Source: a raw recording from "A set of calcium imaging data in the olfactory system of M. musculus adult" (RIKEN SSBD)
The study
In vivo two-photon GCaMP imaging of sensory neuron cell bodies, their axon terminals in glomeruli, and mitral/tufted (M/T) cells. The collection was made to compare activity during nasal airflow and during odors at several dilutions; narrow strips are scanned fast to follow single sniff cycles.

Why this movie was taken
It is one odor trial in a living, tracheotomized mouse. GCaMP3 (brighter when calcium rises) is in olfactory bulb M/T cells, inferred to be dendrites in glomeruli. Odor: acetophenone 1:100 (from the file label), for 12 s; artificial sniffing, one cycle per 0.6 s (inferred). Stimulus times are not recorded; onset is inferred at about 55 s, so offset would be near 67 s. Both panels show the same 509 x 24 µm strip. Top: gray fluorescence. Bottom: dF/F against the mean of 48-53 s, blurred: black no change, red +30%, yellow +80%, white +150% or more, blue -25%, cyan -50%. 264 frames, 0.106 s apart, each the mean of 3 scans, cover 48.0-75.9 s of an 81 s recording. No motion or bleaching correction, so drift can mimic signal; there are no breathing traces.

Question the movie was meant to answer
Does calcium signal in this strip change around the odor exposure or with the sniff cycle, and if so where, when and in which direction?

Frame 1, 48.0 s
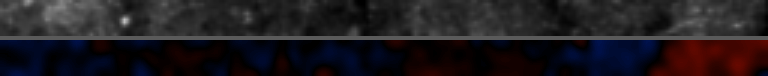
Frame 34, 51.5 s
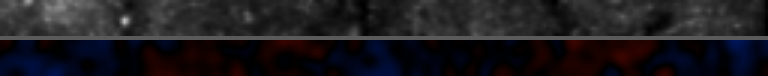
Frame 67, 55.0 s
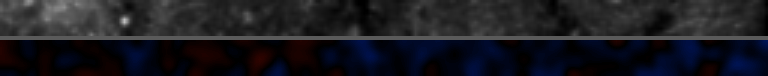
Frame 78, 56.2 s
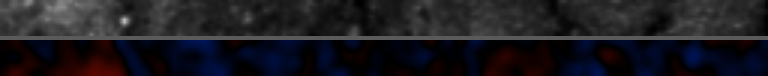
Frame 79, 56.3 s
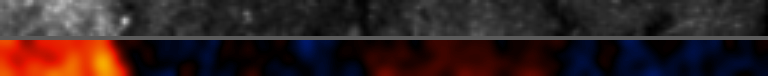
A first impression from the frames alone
Glomerular territories rearrange their phase within the sniff when odor arrives. Before the odor, the adjacent dendrites peak about 0.17-0.19 s before mid-strip and the leading tufts about 0.13 s after it, with swings of only 2-3%. During the odor, leading and mid-strip tufts peak together and the adjacent dendrites peak nearly half a cycle later. The opposition is visible in single frames (mid-strip high and adjacent low at 60.7 and 61.3 s, reversed at 60.4 s). My notes find the pattern in repeat trials. An airflow-driven phase set by mechanical sensitivity could be overwritten by chemical drive with its own latency, or feedforward inhibition could shift the late group. Tissue moves by 0.1-0.2 µm at the sniff pace, so the tiny air-phase signals could be distorted by motion.

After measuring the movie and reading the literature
Odor shifts sniff timing between neighboring olfactory glomeruli
In one strip of a living mouse's olfactory bulb, three neighboring patches of dendrites follow the sniff rhythm at staggered times before odor, and odor rearranges them so that two peak together and the third about half a cycle away, in 4 of 4 trials.

Each inhalation delivers airflow and odor together, and dendrites in the olfactory bulb follow the sniff. In this strip, three neighboring territories change their relative timing when odor arrives, in 4 of 4 trials. What cannot be tested comes first: there is no calcium-insensitive channel, airflow trace, axial-motion measure, second sniff rate or second animal. The claim is about one strip.

Before odor the territories swing by 2-3%. In this movie the adjacent one peaks 0.17 s before mid-strip and the leading one 0.13 s after. During odor, leading and mid-strip peak within 0.01 s of each other and adjacent is displaced by 0.27 s, near half of the 0.6 s cycle. The named frames show it. In two-sniff windows over the four trials, leading follows mid-strip in 24 of 24 air windows and coincides with it (within 0.075 s) in 32 of 32 odor windows. Adjacent precedes mid-strip in 22 of 24 air windows and lies over 0.2 s away in 29 of 32 odor windows.

The air signals are the weak side. Lateral-motion correction leaves the offsets, and slopes of opposite sign share phase, but air amplitudes do change with correction, by up to about a third down or two thirds up for the adjacent territory. Trial 5's adjacent rhythm barely clears noise. A dark gap and a bright spot carry a sniff rhythm above their noise in one trial each. So a partial axial-motion or blood contribution to the 'before' phases stays open. The change at odor exceeds that between air halves and does not depend on detrending. Averaging three scans lowers amplitude but delays all territories alike (inference).

On one extrapolated clock, mid-strip moves 0.06 s at most, leading advances about 0.11 s, and adjacent moves 0.13-0.22 s earlier or the complementary amount later; a cycle cannot tell which. At the first odor sniff, adjacent starts rising about 0.08 s after mid-strip but peaks 0.23-0.29 s after it, in 4 of 4 trials. Delayed excitation or sniff-locked suppression both fit. The reader's proposed causes remain untested.

The phenomenon is known. The record has no paper but matches Iwata, Kiyonari and Imai 2017, 'Mechanosensory-based phase coding of odor identity in the olfactory bulb' (cited), which I could not open. The nearest paper I opened, PMC12506969, states its finding: glomerulus-specific airflow oscillations whose phase shifts when odor is introduced. That 'Fig5-S5' plots these trials is inference. Only this strip's particular offsets are left as new. The observation is real and repeatable, and an example of the source study's main claim.

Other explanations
1. Motion or blood-related modulation sets the air phases (about 10%, mostly axial). Against: lateral correction leaves offsets and phase does not reverse with gradient sign. For: amplitudes change with regression, and two landmarks carry a rhythm in one trial each. It could not explain the large odor rhythms, only the 'before' phases.

2. Noise phase or drifting clock (about 1%). Against: 24 of 24 and 22 of 24 windows agree in sign; trial 5 adjacent alone would not be convincing.

3. Scattered light from neighbours makes the adjacent odor rhythm (about 3%). Against: bleed-through would be in phase with the bright neighbours, whereas adjacent is opposed to both.

4. Chemical latency versus feedforward or lateral inhibition: both alive, roughly 50:50; needs OSN imaging, inhibition block or other sniff rates.

5. Mixture of mitral and tufted dendrites, which fire at different respiratory phases (stated), reweighted by odor: possible contributor (about 25%, compatible with the main explanation).

6. Averaging or excerpting (about 1%). Frames are 3-scan means, 5.7 per sniff; this lowers amplitude but delays every territory equally, and one scan (about 35 ms) sets no between-column lag of this size (inference). A faster rhythm near 7.8 Hz could alias onto the sniff rate but would be damped about fivefold and would have to hold sniff phase (inference).

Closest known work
Nearest opened: PMC12506969 (passages), which states that odors shift the phase of glomerulus-specific airflow oscillations, citing Iwata et al. 2017. Same: the phenomenon. Differs: its own work is on airflow discrimination. Left as new: only the particular offsets of this strip.

Iwata et al. 2017 Neuron (no PMC id; not opened): same phenomenon and probably the same data.

PMC7378796 (passages): sniff-locking in OSNs, mitral and tufted cells and odor-evoked phase shift in putative mitral cells; single-cell recordings and natural breathing rather than paced glomerular tufts.

PMC6597857 (passages): inhalation-linked M/T latencies and suppression under artificial inhalation; no air-to-odor phase rearrangement in the passages read, air responses rare.

PMC8059884 (passages): glomerulus- and odor-specific input latency; glutamate imaging.

PMC10957668 (passages): mitral and tufted cells fire at different respiratory phases.

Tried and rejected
Lateral motion as the source of air phases: registration, motion regressors and gradient split leave the offsets, though amplitudes change. Phase drift: air halves agree in sign. Detrending choice: no effect on the result. Clipping at most 0.5% in lead, 0 elsewhere; no repeated frames in the main movie. Fourth and far-right territories in air: no reliable rhythm (0.5-2.4 times their error), not used. Landmarks as static controls: imperfect, since the bright spot may itself be a labeled cell. Return of air phases after odor: not testable, since lead stays about 20% rhythmic and adjacent falls to 0.1-0.8%. Source paper not found in PMC.

